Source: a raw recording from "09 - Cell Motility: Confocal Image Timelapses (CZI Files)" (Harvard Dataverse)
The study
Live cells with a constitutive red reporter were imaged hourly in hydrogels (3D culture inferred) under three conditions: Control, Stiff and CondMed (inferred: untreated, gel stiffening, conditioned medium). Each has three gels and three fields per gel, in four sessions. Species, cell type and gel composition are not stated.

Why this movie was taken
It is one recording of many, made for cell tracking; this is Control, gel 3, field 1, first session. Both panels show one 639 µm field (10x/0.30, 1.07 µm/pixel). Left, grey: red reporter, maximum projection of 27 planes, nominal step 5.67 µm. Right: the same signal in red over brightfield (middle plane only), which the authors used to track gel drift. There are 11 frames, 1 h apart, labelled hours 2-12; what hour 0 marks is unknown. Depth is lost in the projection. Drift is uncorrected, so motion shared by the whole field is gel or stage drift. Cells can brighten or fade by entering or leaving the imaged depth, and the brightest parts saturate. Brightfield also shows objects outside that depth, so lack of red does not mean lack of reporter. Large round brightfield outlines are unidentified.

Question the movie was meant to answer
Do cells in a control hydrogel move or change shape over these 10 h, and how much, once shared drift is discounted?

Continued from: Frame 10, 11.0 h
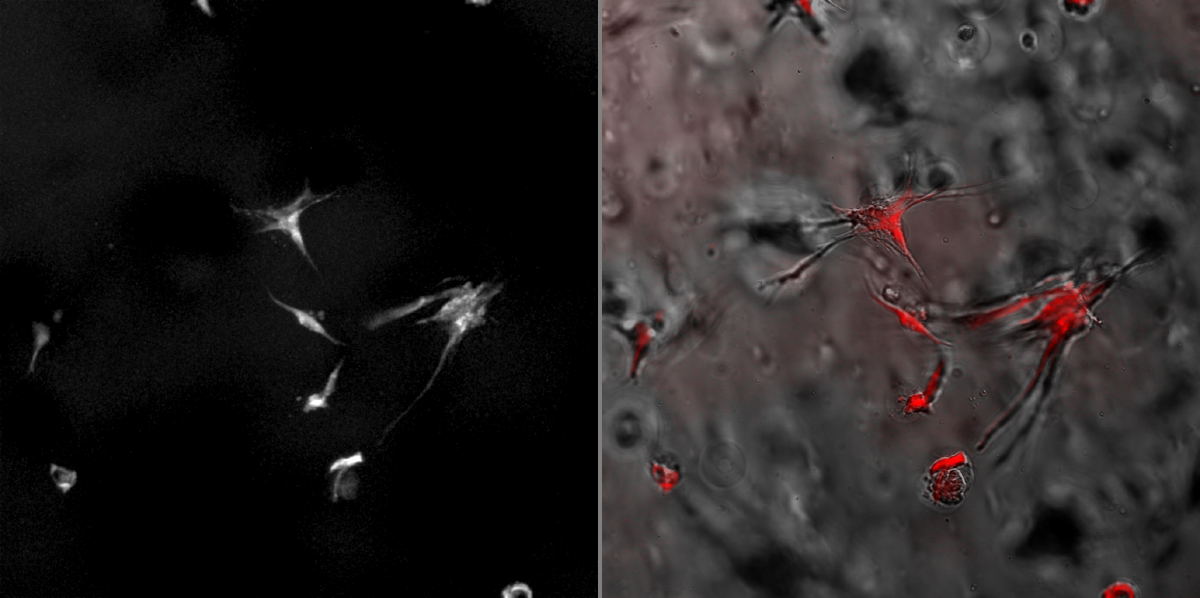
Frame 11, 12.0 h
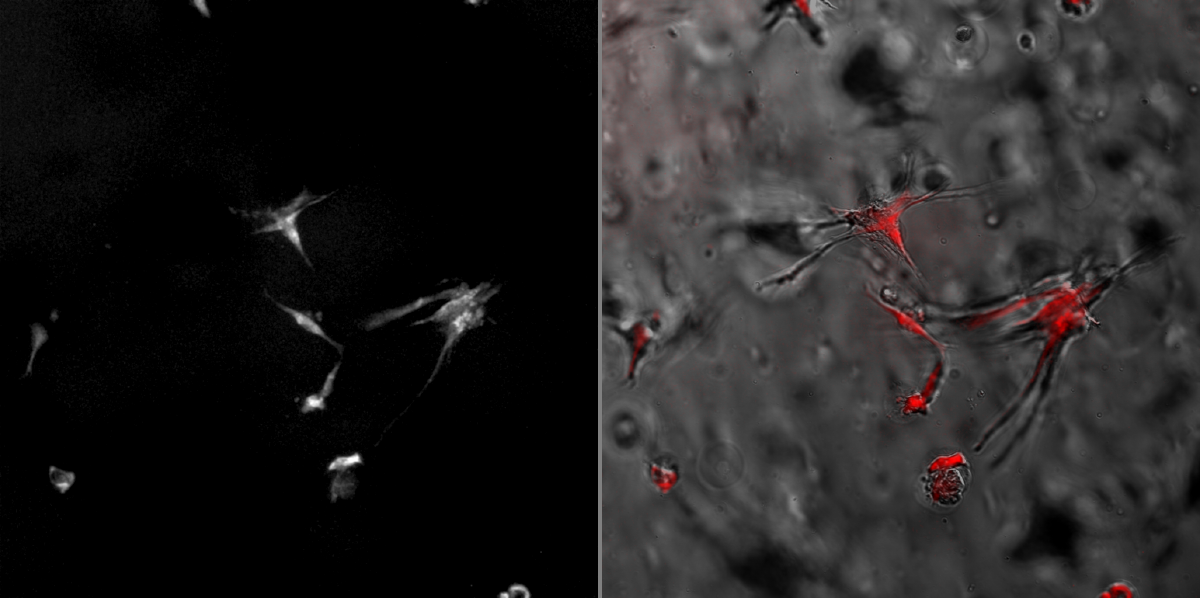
The cells end the recording still anchored: they share about 2.5-3 µm of drift and no outline clearly moves beyond it. The compact cell keeps its process alongside the granular partner. The strand's foot is now broader, with a dark mass there in brightfield, while the cap dims and becomes mottled, so material may be passing from cap to strand, although imaging also dims this hour. The partner is not visibly enclosed.

In the slender pair, the upper cell's near tip sends a branch down toward its neighbour, nearly closing the gap in projection, while the neighbour's arm does not advance. The branch appears in brightfield and despite dimmer imaging, so renewed tip extension is plausible, but such branches have come and gone before and a junction remains unproven.

Poorer detection explains the loss of reporter from the stellate cell's lower arm, because brightfield still shows most of the length gained at 11 h. The large cell's upper-right arms are traceable farther again in brightfield, only to about where they were seen at 2 h and 8 h, so this is not growth.

Over these 10 h, control cells in this field therefore remodel their edges, often reversibly and by roughly 5-15 µm, without clear body migration. The stellate cell adds a slower change: its reporter-filled mass has shifted about 8 µm away from its left arms while the main arms stayed put. Stable adhesion or mesh confinement could hold these cells; this movie cannot separate the two.

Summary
Spread cells in 3D gels generally extend actin-driven protrusions and grip the matrix. They travel only if contraction, adhesion release and passage through the mesh let the body follow; where several protrusions compete, translocation is slow (PMC9395190). Here the cells were already spread or compact at 2 h, and their outlines stayed in place to 12 h apart from shared drift, which was fastest early (about 4-5 µm per hour) and stayed below 3 µm per hour from 5 h.

Their edges remained active. The lower slender cell put out a stub at 4 h that lengthened unevenly into a spur by 8 h and was retracted by 9 h, with no advance of the body. The upper slender cell repeatedly formed and withdrew a branch toward its neighbour, nearly meeting it in projection at 12 h. The compact cell's cap flattened, then from 10 h sent a process 35-40 µm along its granular partner. The stellate cell's reporter drained from its left side, mostly between 3 and 8 h, and its lower arm grew about 10 µm at 11 h. The large cell's long process kept its course and tip. Other gains and losses of reporter in the arms, especially the dimming at 10 and 12 h, probably reflected detection: other control gels dimmed at the same hours.

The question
The movie answers this partly. Comparing 2 h with 12 h, the stellate, slender, large and compact cells all shift together by roughly 17-18 µm, as does the round outline in the gel, so no cell body clearly migrates within about 3 µm of uncertainty. The stellate cell is a partial exception: its arms stay fixed, but the centre of its reporter-filled mass moves about 8 µm, which could be internal redistribution, an early stage of movement or a slow tilt.

Shape does change, mostly locally and often reversibly by about 5-15 µm: the spur (4-9 h) and the upper slender tip (2-12 h) show this best. The compact cell's process (10-12 h) is larger and had not reversed by the end. Exact protrusion lengths, movement in depth and the cause of the stillness remain unresolved. One field of few cells cannot represent all control gels.

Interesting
1. A bright, deformable cap lies over a granular, immobile partner, and from 10 h extends a process along its side. It could be a live cell beginning to wrap or engulf a dying one, as fibroblasts can do in culture (PMC6796833), or a single degenerating cell. I am confident in the new process and moderately confident that the cap is alive; engulfment is a guess. Nuclear, membrane and viability or annexin V labels in full stacks, followed beyond 12 h, would separate these.

2. The slender pair's gap repeatedly closes and reopens, mainly because the upper cell's tip forms and loses a branch, seen in reporter and brightfield alike. The tips may probe or signal to each other, or merely overlap at different depths. I am confident that this tip remodels, but not that the cells touch. Higher-resolution 3D imaging with junction labels would test contact, and removing one cell by laser would test whether it influences the other.

3. The stellate cell's reporter leaves its left side while brightfield arms persist there. The arms could be thin processes emptied of cytoplasm, out-of-depth processes, or in part tracks left in the gel. The shift is measured, its cause is not. A membrane dye, a fluorescent gel and deeper stacks would distinguish them.

